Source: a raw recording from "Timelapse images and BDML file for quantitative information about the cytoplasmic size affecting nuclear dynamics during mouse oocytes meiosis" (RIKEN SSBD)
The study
The authors followed live mouse oocytes with normal, experimentally halved or doubled cytoplasm through meiosis I by 3D confocal time-lapse, to test how cytoplasm size affects the acentrosomal spindle and chromosome alignment.

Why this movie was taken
It is one of several recordings made to track kinetochores and chromosome positions. Whether this oocyte's cytoplasm was normal, halved or doubled is not recorded. Magenta: chromosomes (H2B-mCherry). Green: kinetochores (2mNeonGreen-CENP-C). The spindle is unlabelled and may be seen side-on, tilted or end-on. The single panel is a 53 µm field around the chromosomes, smaller than the cell, at 0.133 µm per pixel. There are 91 frames, listed as 3 min apart, 0 to 270 min from the first frame shown; time of nuclear envelope breakdown is not recorded, and it may cover only part of meiosis I. Each frame is a maximum projection of 29 planes 1 µm apart, lightly smoothed, with fixed contrast per channel, so depth is lost. Files were joined and reversed to play forward, a direction inferred from meiotic stages. Whole-field shifts may be microscope re-centring (inferred).

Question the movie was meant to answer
How do the chromosomes and their kinetochores move and become arranged over time during meiosis I?

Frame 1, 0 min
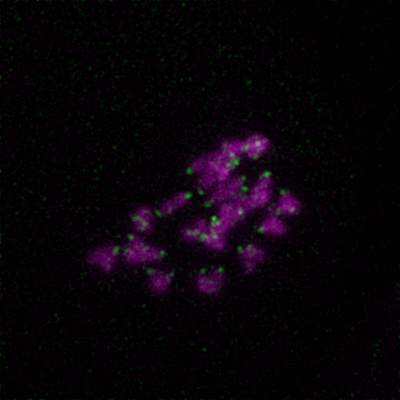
A mouse oocyte is dividing its homologous chromosomes in meiosis I. Its 20 bivalents are homolog pairs held together by chiasmata and arm cohesion, and mouse centromeres lie near the chromosome ends. CENP-C marks the inner kinetochore. In meiosis I, sister kinetochores act together, so each bivalent normally presents two functional kinetochores that must attach to opposite poles. From other work, mouse oocytes lack centrioles; microtubules nucleate from many organizing centres and around chromatin, and sort only gradually into two poles. Bivalents therefore have to be captured, corrected and aligned while the spindle is still being built. The study asks how cytoplasmic volume affects this process, although this cell's volume is unknown.

The oocyte appears to be in prometaphase I, probably early. The chromosomes are condensed but form no plate: a crowded central group and separate outlying bivalents span nearly 30 µm. Several outer bivalents carry their CENP-C foci on the side facing the group, perhaps because they are drawn toward a young microtubule mass, while one slender bivalent has foci at opposite ends, suggesting it may already be stretched between opposing pulls. Without labelled microtubules, neither attachment can be confirmed, and projection could make separated bivalents look crowded.

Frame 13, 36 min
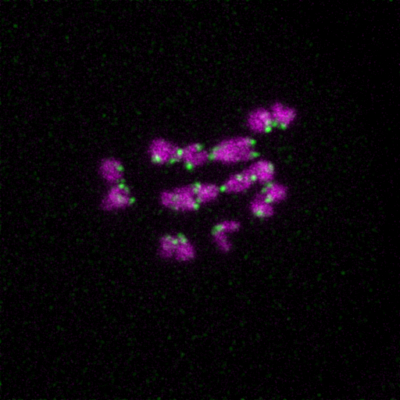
The oocyte is still in prometaphase I, but its bivalents are moving out of the crowd into an open arrangement. The central group stays crowded through about 12 min, then breaks up into distinct bivalents and small clusters, while the whole set still spans roughly 26 to 28 µm, so this is redistribution rather than expansion.

Outer bivalents at the lower, left and right margins draw together in pairs, keeping their CENP-C foci mostly inward. One becomes a V with its foci at the bend and its arms trailing outward, as expected if both kinetochores face the same microtubule mass and are not yet bi-oriented. Several inner bivalents lie roughly parallel with foci toward opposite ends, suggesting a shared axis and perhaps early stretching.

In other mouse oocytes, chromosomes move to the surface of the growing microtubule mass and form a prometaphase belt before aligning. That probably explains this pattern, though the spindle is unseen and a changing view could also separate overlapping bivalents.

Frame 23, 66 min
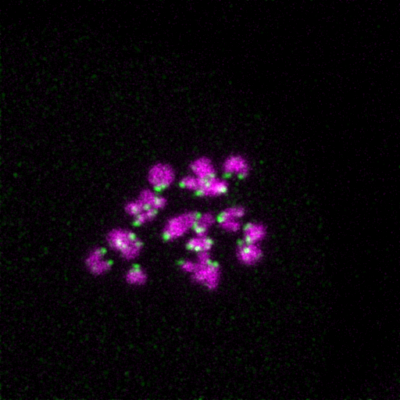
The oocyte remains in prometaphase I. Its bivalents are changing places and orientation but have not aligned: the set still spans about 24 µm and forms no plate.

Until about 45 min, several inner bivalents become clearly spindle-shaped, with CENP-C foci at opposite tips along a similar axis. This strengthens the case that some homologous kinetochores are already pulled apart while chiasmata hold the pair together. From 51 to 60 min the inner rows separate, leaving an open curve of bivalents around a chromatin-poor gap and an inner cluster. Some bivalents are still stretched at 66 min, but their shared axis is less clear.

Most outer bivalents keep their foci inward, and a V-shaped one is still present, so bi-orientation is probably incomplete. The mixture fits bivalents held around an unseen microtubule mass whose poles are still sorting, with attachments turning over. Spindle rotation or tilt could also produce some of the opening.

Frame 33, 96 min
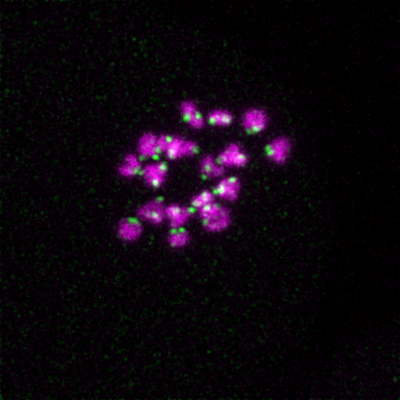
The oocyte remains in prometaphase I: its bivalents are still exchanging places without net congression. The set draws out slightly lengthwise by 81 min, with bivalents stranded at both ends, then becomes more compact by 90 min. It still spans roughly 24 to 26 µm at 96 min.

Bivalents that crossed the middle at 72 to 75 min shift aside, opening a chromatin-poor gap of about 6.5 µm by 81 min, but other bivalents move into it and it is down to about 4.5 µm by 90 min and only about 5 µm at 96 min. Bivalents riding on the surface of an unseen microtubule mass, as in the prometaphase belt of other mouse oocytes, would explain the gap, but its narrowing shows that no stable ring has formed yet. At 90 min several inner bivalents again lie nearly parallel with CENP-C foci at opposite tips. That argues against a purely end-on ring and suggests a recurring, perhaps unstable, spindle axis.

Several peripheral bivalents stay rounded with both foci facing inward, so they are probably not bi-oriented. The less obvious shared axis at 96 min could reflect attachment turnover or spindle tilt.

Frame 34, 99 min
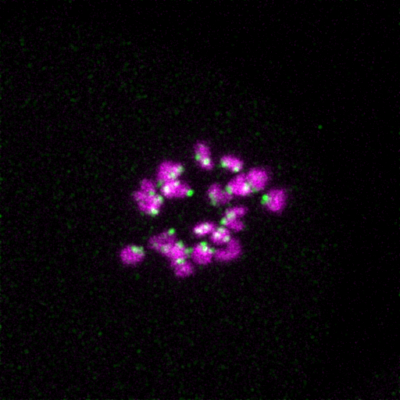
The oocyte is still in prometaphase I, and its bivalents draw in slightly without aligning. The whole set shifts by several micrometres together, which may be re-centring, so only movements relative to neighbours are informative.

The clearest is a rounded outer bivalent that closes from about 5 to 2.5 µm on an inner neighbour in 3 min. Its CENP-C foci already faced inward, so its kinetochores were probably pulling it along microtubules toward the spindle mass, although motion in depth could exaggerate the approach. Other outer bivalents at the right and lower left stay apart with foci inward, and so are probably still not bi-oriented.

On the left of the open centre, one bivalent keeps foci at opposite ends, with one focus at a drawn-out tip, consistent with sustained tension across its chiasmata. On the lower right, an overlapping clump resolves into separate bivalents, probably by local rearrangement or a changed view. The open centre persists, still consistent with a belt around unseen microtubules.

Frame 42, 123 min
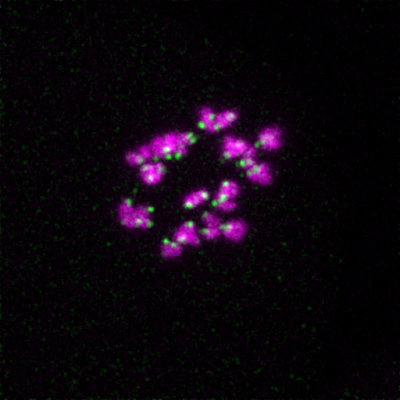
The oocyte is still in prometaphase I, but its bivalents now form a clearer belt around a chromatin-poor centre. By 111 min bivalents to the upper left have gathered into a curved row, and by 123 min several of their CENP-C foci line its inner face with arms outward. This strengthens the belt interpretation: kinetochores probably engage an unseen microtubule mass while chromatin stays at its surface.

The lone bivalent at the lower left joins a neighbour between 111 and 120 min, and the right-hand outlier also closes in. An upper-right bivalent remains apart with its foci inward, so recruitment is uneven. The set still spans about 24 µm without a plate.

One slender inner bivalent keeps foci at opposite tips throughout, consistent with sustained tension and probable bi-orientation. It tilts along with the long axis of the surrounding set from 114 to 120 min, suggesting that the whole spindle assembly turned, rather than that this bivalent lost attachment.

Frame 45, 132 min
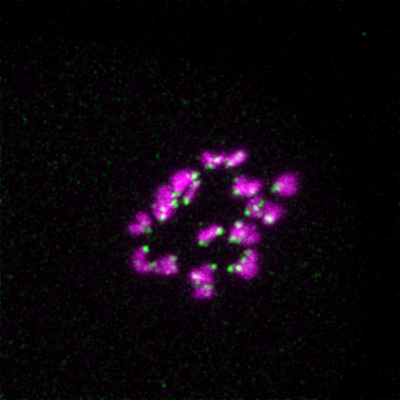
The oocyte is still in prometaphase I, and its belt persists as an oblong ring, about 25 µm by 18 µm, rather than collapsing into a plate; it lengthens to almost 27 µm at 129 min and then draws back. The upper-left row loosens by 126 min and closes again by 132 min into a steeper row along the chromatin-poor centre. On its inner face a slender bivalent now stands out, with CENP-C foci at opposite tips, so at least two bivalents probably are bi-oriented and under tension. The earlier one keeps its opposed foci.

At the bottom of the ring, chromatin is drawn into a thin strand toward a neighbouring CENP-C focus at 129 min. By 132 min the strand is gone and the two groups are separated. A pull followed by release would explain this, perhaps as an incorrect attachment detached, but overlap hides which bivalent owned the focus.

The upper-right outlier still has both foci inward and has not joined the belt. The downward shift of the whole set after 129 min is probably re-centring.

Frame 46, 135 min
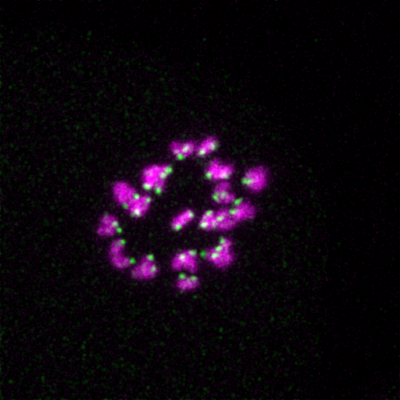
The oocyte is still in prometaphase I, and its ring of bivalents persists while its members loosen from one another; the set still spans about 23 µm. Nearly all chromosomes shift together by about 4 µm, which may be re-centring, so only relative movements count.

The upper-left row breaks up as two bivalents move outward, away from the slender one, and the joined pairs at the lower left and bottom separate. The freed lower-left bivalent is bowed, with CENP-C foci at its two tips facing the centre and its chromatin curving outward. The lowest bivalent also has both foci inward. This fits kinetochores engaging an unseen microtubule mass while arms stay outside, without proving bi-orientation.

On the right, one outer bivalent leaves its upper neighbour and joins the cluster below, suggesting sliding along the belt rather than congression. The inner slender bivalent keeps opposed foci, so its tension probably persists, though it tilts by roughly 10°. The upper-right outlier remains unrecruited.

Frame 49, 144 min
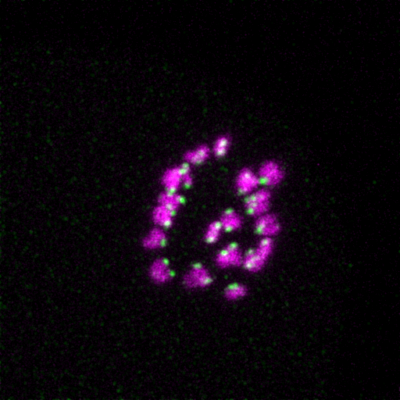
The oocyte is still in prometaphase I, and its belt of bivalents turns as a whole while drawing in slightly around its open centre. Since 135 min the chromosomes have rotated together by about 12 to 14°, mostly after 141 min, and the inner slender bivalent has tilted the same way by about 20°, so the spindle assembly is probably turning and carrying its bivalents with it. The set does not lengthen: its greatest span falls from about 24 to 23 µm and its outline becomes a little rounder, with no plate. Meanwhile the left-hand bivalents close into a curved row with most CENP-C foci inward, and the crowded right side spreads into another row; some tilt of the ring could add to this.

The upper-right outlier finally closes on its neighbour, from about 5 to 3.5 µm, with foci still inward, consistent with kinetochore-led recruitment. The bowed lower-left bivalent becomes compact by 141 min and its foci draw closer, suggesting lost stretch or turning in depth.

The inner slender bivalent keeps opposed foci throughout. A second bivalent, now clear of the right-hand cluster, lies beside it with foci at opposite ends, and so may also be bi-oriented.

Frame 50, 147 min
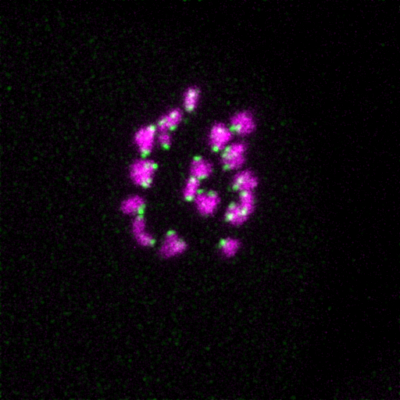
The oocyte is still in prometaphase I, with the open belt about 22 to 23 µm long and 18 µm wide and no plate, so its size is unchanged while the assembly keeps turning and attachments keep changing. The whole set shifts about 6 to 7 µm together, probably re-centring.

The lower-left bivalent draws out again into a bow, its CENP-C foci at the tips moving from about 2 to 4 µm apart. Renewed opposing pull after a transient loss fits, though turning in depth could also lengthen it.

The inner slender bivalent and its companion keep opposed foci. The slender one turns nearly 20° further in the same direction as before, while the set as a whole rotates only about 6° that way, so this bivalent is probably also swinging into line with a spindle axis; several left-side bivalents share roughly its new direction. Below them, a rounded bivalent closes from about 4 to 3 µm on the slender one with both foci leading, consistent with kinetochore-led inward movement without bi-orientation.

On the left, two neighbours now overlap and gaps open around them, so the row is still loosely arranged.

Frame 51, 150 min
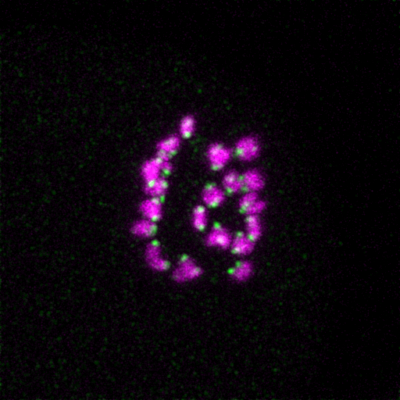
The oocyte is still in prometaphase I. Its bivalents spread into files along the belt rather than congressing, and the set stays about 22 µm long and 18 µm wide. The overlapping pair on the left separates, leaving a nearly continuous row beside the chromatin-poor centre. One newly distinct member carries CENP-C foci at its two ends along the row. On the right, two clumps also resolve, exposing another slender bivalent with opposed foci.

These two, the inner slender bivalent and its companion now lie roughly parallel to the belt's long axis, strengthening the case for a shared spindle axis. All four may be bi-oriented but lie at different levels along it, so orientation probably precedes equatorial alignment. A turn or tilt of the assembly could also separate overlapping bivalents.

The rounded bivalent that had approached the slender one backs off to about 3.5 µm, so its inward movement was not sustained. The bowed lower-left bivalent stays extended. The downward shift of the whole set is probably re-centring.

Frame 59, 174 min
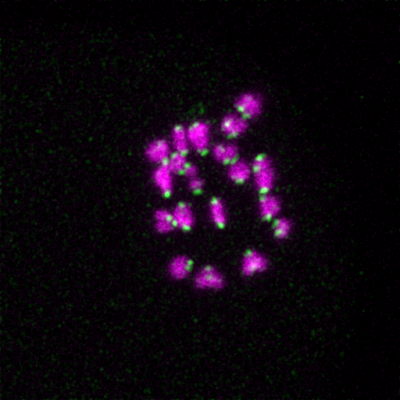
The oocyte is still in prometaphase I. More bivalents come under opposing pull along one axis, yet they remain unaligned. The chromosomes rotate together by nearly 20° more until about 165 min and then largely stop turning; the slender bivalent's axis is steady from about 156 min, so a spindle axis has probably settled. The set lengthens from about 22 to 24 µm by 162 min, then to 26 µm at 174 min, with little change in width, which fits spindle elongation or a changing tilt. By 174 min a faint patch in the CENP-C channel, away from any chromosome, appears at the upper end of this axis; it could mark a pole region, but nothing identifies it.

The inner slender bivalent stretches, its CENP-C foci moving from about 2.5 to 3.4 µm apart with some fluctuation, so chiasmata are probably resisting stronger pull. Another slender bivalent emerges from the left cluster at 165 min; by 174 min its foci are about 3.5 µm apart and its chromatin thins in the middle. Several bivalents on both sides now share this direction, further supporting a common spindle axis.

Bi-orientation remains uneven. The bowed lower-left bivalent becomes round by 159 min, with both foci inward, and stays so, probably having lost tension. The rounded bivalent below the slender one retreats from 3.5 to nearly 8 µm, mostly between 153 and 162 min, joining two others at the lower end, perhaps near a pole.

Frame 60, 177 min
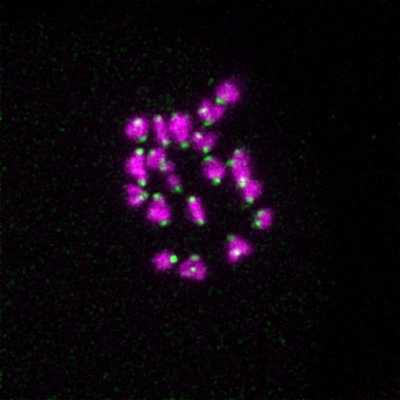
The oocyte is still in prometaphase I. Its bivalents reshuffle along the existing files without aligning, and the set stays about 26 µm long, so its lengthening has paused. All chromosomes shift together by about 3 µm, probably re-centring.

Relative to the rest, a left-hand bivalent with both CENP-C foci inward slides about 2.5 µm up its row, leaving its lower neighbour. This suggests lateral movement along unseen microtubules rather than stable bi-orientation. Above it, the upper-left bivalent separates from the row and shows foci on opposite faces. In the right half, another bivalent draws away from its upper neighbour, from about 3 to 4 µm, and now displays foci at opposite ends along the shared axis. Both may be bi-oriented, though overlap could have hidden this before.

The inner slender bivalent and the thin-waisted one stay stretched, so their chiasmata probably remain under tension. The rounded lower-left bivalent's two foci merge into one bright spot, probably by overlapping in depth; it still shows no sign of opposing pull.

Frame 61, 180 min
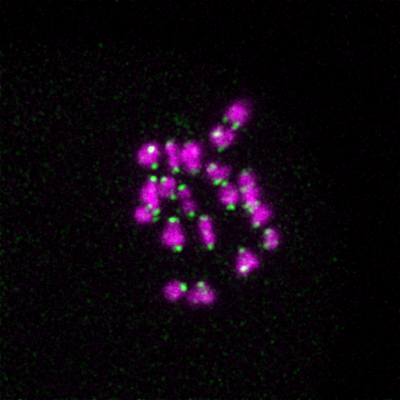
The oocyte is still in prometaphase I. Individual bivalents keep repositioning within the files without making a plate, and the set stays about 26 to 27 µm long. All chromosomes shift by about 3 to 4 µm together, probably re-centring.

Relative to the inner slender bivalent, the lower-right bivalent moves about 1 µm up toward the belt, while the two at the lower end stay behind. This could be the start of its congression, but one step does not establish that. The left-hand bivalent that slid up its row now holds its place, both CENP-C foci still inward, while the stretched bivalent above settles down onto it until the two overlap; the slide has paused.

The thin-waisted bivalent separates from its upper-left neighbour, exposing its own upper focus and foci at opposite ends of that neighbour, which may also be bi-oriented. The inner slender bivalent's foci widen from about 3.3 to 3.9 µm, consistent with stronger tension or less tilt. The rounded lower-left bivalent still shows no opposing pull.

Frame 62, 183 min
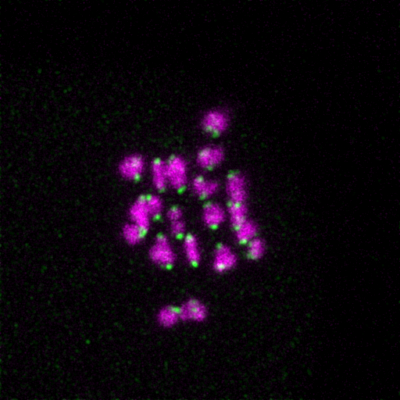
The oocyte is still in prometaphase I, but its central bivalents begin to concentrate while stragglers remain at both ends. The whole set shifts by about 3 µm together, probably re-centring.

Relative to its neighbours, the lower-right bivalent climbs another 3 µm, about three times its previous step, and reaches the level of the inner slender one. Its CENP-C foci lie at opposite ends along the shared axis, so sustained congression with probable bi-orientation is now more convincing. Its arrival shortens the central group from about 20 to 17 µm.

The uppermost bivalent does the opposite, retreating from its neighbour from about 3.7 to 4.8 µm with both foci still inward, and the pair at the lower end stays behind. The whole set therefore lengthens to about 29 µm. These stragglers probably lack balanced pull and may lie near the poles.

The bulky bivalent beside the slender one tapers at its upper end as its foci widen from 3.8 to 4.3 µm, suggesting rising tension. The slender and thin-waisted bivalents stay stretched.

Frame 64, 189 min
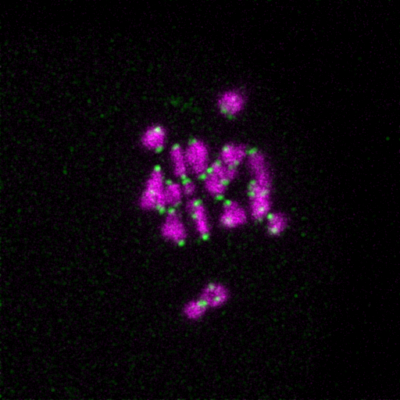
The oocyte is now in late prometaphase I, with most of its bivalents congressing into a loose equatorial band while polar stragglers are left out. The central group shortens along the shared axis from about 17 to 14 µm while staying about 19 µm wide, so for the first time it is clearly broader than long. Both sides contribute: an upper-right bivalent moves about 4 µm toward the inner slender one over two similar steps, and the lower-right one climbs a further 1.5 µm or so.

Most members carry CENP-C foci at opposite ends along this axis, consistent with widespread bi-orientation. The thin-waisted bivalent's foci appear to widen from about 3.6 to 4.7 µm, its middle almost chromatin-free, suggesting strong tension on its chiasmata, though overlap makes focus ownership uncertain.

The uppermost bivalent and the lower pair are left farther from the band, stretching the whole set to about 30 µm. The upper-left bivalent keeps opposed foci but stays almost where it was along the axis while its upper neighbours move in, so a gap of about 2 µm opens beside it; bi-orientation, if that is what its foci show, has not yet brought it to the equator.

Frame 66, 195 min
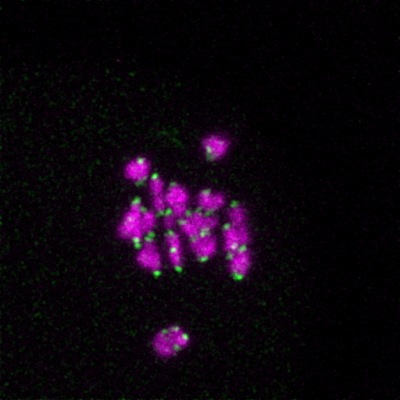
The oocyte is still in late prometaphase I, and its equatorial band is consolidating sideways while the polar stragglers stay out. The band narrows from about 19 to 17.5 µm, mainly because the lower-right edge bivalent tucks against the right-hand file. It gets there by a detour: at 192 min it slips about 3 µm toward the lower pole as it elongates, then returns by 195 min. Its CENP-C foci spread from about 2 to 3 µm by 192 min and nearly 4 µm at 195 min as its chromatin elongates along the shared axis. New or stronger opposing pull probably explains this, though a turn out of depth could contribute and overlap blurs focus ownership.

Two bivalents right of centre close from about 5 to 3.5 µm and now overlap, while the inner slender one stays stretched. Band length is about 14 µm, as before.

The lower pair retreats about another 1 µm and overlaps into one mass, its foci mostly toward the band. The uppermost bivalent remains about 7 µm from its neighbour, foci inward, so neither end shows congression. The upper-left bivalent keeps opposed foci but stays outside. The set's shared 5 µm shift is probably re-centring.

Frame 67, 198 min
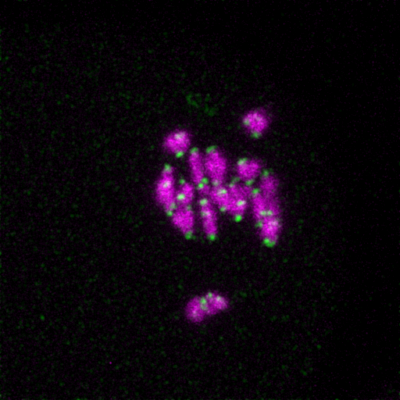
The oocyte is still in late prometaphase I, and its central bivalents pack a little more tightly toward a common equator. The band shortens from about 14 to 13 µm along the shared axis and narrows from about 17.5 to 16.5 µm. Relative to the inner slender bivalent, the lower bivalents left and right of it rise by about 1 µm and a narrow upper-left one descends slightly, as expected if bi-oriented pairs are centring between two poles. These single-step movements are small, and a slight tilt could contribute.

On the left, a clump resolves into two bodies. The outer one is drawn out along the axis with CENP-C foci at its tips nearly 6 µm apart, but it also carries a focus part-way along, and three bivalents lay on this side at 183 min. It is therefore probably two overlapping bivalents, and its length cannot be read as stretch of one pair.

The uppermost straggler closes from about 7 to 6.5 µm on its neighbour as its foci separate to about 2 µm, one facing the band and one sideways. Reorientation is plausible, but not bi-orientation. The lower pair becomes distinguishable again and stops retreating, still unaligned. The whole set's roughly 6 µm shift is probably re-centring.

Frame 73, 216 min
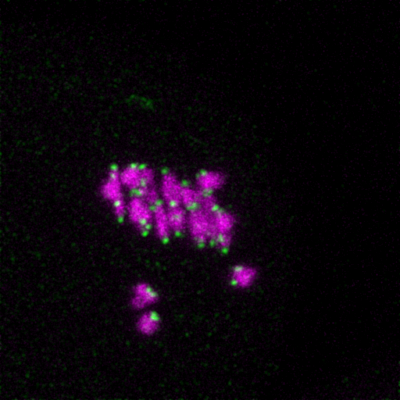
The oocyte is still in late prometaphase I. Its band thins to about 10 µm across its own plane, but one straggler overshoots the equator instead of joining it. The uppermost bivalent starts slowly, then after 204 min appears to run down the band's right edge at about 2 µm/min, ending below it at 216 min after some 20 µm relative to the slender bivalent. Its CENP-C foci both face the band's side, so the move probably reflects transport or sliding toward the opposite pole without balanced bi-orientation. It passes close to another bivalent around 207 to 210 min, so a swap of identity is possible.

The upper-left bivalent does congress, moving over 4 µm inward to join the band by 213 to 216 min, probably as its opposing pulls became balanced. Central bivalents also fill the band's lower gap. The band now lies about 20° oblique to the axis of its stretched bivalents, so it still covers some 14 µm along that axis and is not yet a clean metaphase plate.

The lower pair turns from side-by-side to stacked and separates, with foci still on one side and no net congression.

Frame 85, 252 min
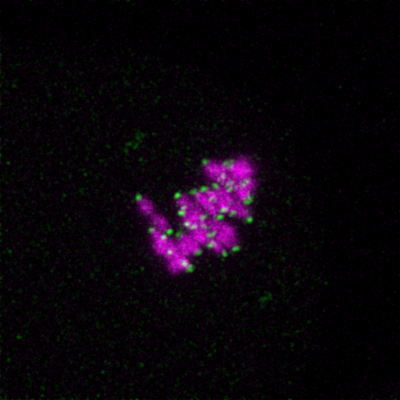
The oocyte gathers its last stragglers and reaches a near-metaphase I arrangement, tightest at 240 to 246 min and then loosening. The right-hand straggler rejoins the band by 222 min, so its overshoot was reversed. The lower pair closes in and elongates by 228 min, with CENP-C foci spreading along it and one at a drawn-out tip, and merges with the band's left end by 234 min. Newly acquired opposing attachments probably drove this congression after more than an hour near one end. With every bivalent gathered, the band shortens to about 11 µm along the axis by 19 µm wide at 240 to 246 min, then slackens to about 12.5 by 17 µm at 252 min.

The stretched bivalents' axis turns by roughly 25°, suggesting spindle rotation, and the band turns further, from oblique to roughly perpendicular to it. The faint non-chromosomal patch that has stayed beyond the band's upper face since about 174 min turns with the axis, and from about 240 min a second one appears intermittently on the opposite side, about 27 µm away. The two may mark the spindle poles, but their identity is unknown.

Gaps open by 246 min, and from 249 min a slender left-hand bivalent projects toward the upper-left pole region, probably under strong or unequal pull. Homologs have not visibly separated, so anaphase has not begun.

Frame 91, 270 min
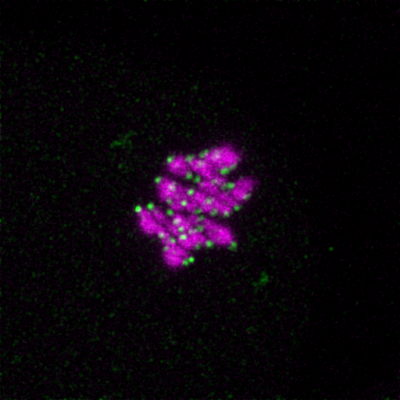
The oocyte holds a loose near-metaphase I arrangement, but its bivalents keep oscillating and homologs have not visibly separated by the end of the recording. The band stays about 17 µm wide but loosens along the axis, from about 12.5 µm at 252 min to 14 or 15 µm from 258 min on, as individual bivalents move out of it on both sides. The faint signals on either side stay about 26 to 27 µm apart along the bivalents' shared axis, which fits spindle poles but does not identify them.

The slender left-hand bivalent draws back by 261 min, bringing its leading CENP-C focus level with its neighbour's, so its excursion was recoverable. Another bivalent projects toward the opposite pole from 255 min, its foci 5 to 6 µm apart, then partly recedes by 270 min. At the upper edge, a rounded bivalent stands apart from 258 to 264 min and appears to rejoin by 267 min, although overlap leaves its identity uncertain.

Opposing pulls probably recentre these bivalents while chiasmata keep homologs joined. Gaps persist, so alignment is still dynamic; whether anaphase follows is unknown.

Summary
The oocyte spends most of this recording bringing its bivalents under balanced pull from two poles, and only late in it lines them up. From 0 to about 36 min a crowded prometaphase I set opens out. By 123 min the bivalents form a belt around a chromatin-poor centre, many with CENP-C foci inward and arms outward, probably on the surface of an unseen microtubule mass. Slender bivalents with foci at opposite tips appear early. Between about 129 and 165 min the whole set rotates by some 40 to 50°, after which an axis shared by several stretched bivalents, already emerging at 150 min, stays steady, suggesting that homologous kinetochores pull apart along a settled spindle while chiasmata hold. The set lengthens to about 26 µm by 174 min. Congression then follows: the central group shortens from about 20 to 14 µm between 180 and 189 min, leaving polar stragglers. One appears to overshoot the equator by 216 min and return by 222 min; the lower pair joins by 234 min. The band is tightest at 240 to 246 min, about 19 by 11 µm, then loosens to about 17 by 14 µm by 270 min, with no visible homolog separation.

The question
The movie answers the question partly. It shows the sequence well: scattered bivalents (0 min), a belt with mostly inward kinetochores (123 min), files with several bivalents sharing an axis (150 min), an equatorial band with stragglers (189 min), a gathered band (240 to 246 min) and a looser one with many kinetochores facing either side (270 min). Alignment is uneven: bivalents slide, retreat and overshoot, and opposed foci often precede arrival at the equator. Attachments and tension remain inferred because microtubules are unlabelled, and projection confuses stretch with tilt and hides identities. Anaphase is not seen, and this single cell of unknown volume cannot show how cytoplasm size matters.

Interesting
1. Some bivalents carry stretched, opposed kinetochores well before they align (150 to 183 min), and one with opposed foci stays outside at 189 min while its neighbours move in. Bi-orientation may be insufficient for centring until poles and forces balance. In other mouse oocytes, chromosomes that move to the inner equator stretch earlier than outer ones (PMC12457643), which fits the early slender inner bivalents here. Moderately sure; test with 3D kinetochore tracking, labelled microtubules and cold-stable fibre staining.

2. The uppermost straggler appears to run about 20 µm past the equator at about 2 µm/min (204 to 216 min), foci on one side, then returns. This could be transport along microtubules or a switch of pole attachment. Low to moderate confidence, because it may have swapped identity with a bivalent at the band's edge; test with faster 3D imaging and inhibition of CENP-E or dynein.

3. Faint signal in the CENP-C channel lies beyond the band's upper face from about 174 min, turns with the bivalents' axis, and is joined by a second patch on the other side from about 240 min, 26 to 27 µm away. It may mark spindle poles, or be autofluorescence or non-specific label; no such pair was obvious in two companion recordings. Position fairly sure, identity unsure; test with pericentrin co-labelling and uninjected controls.

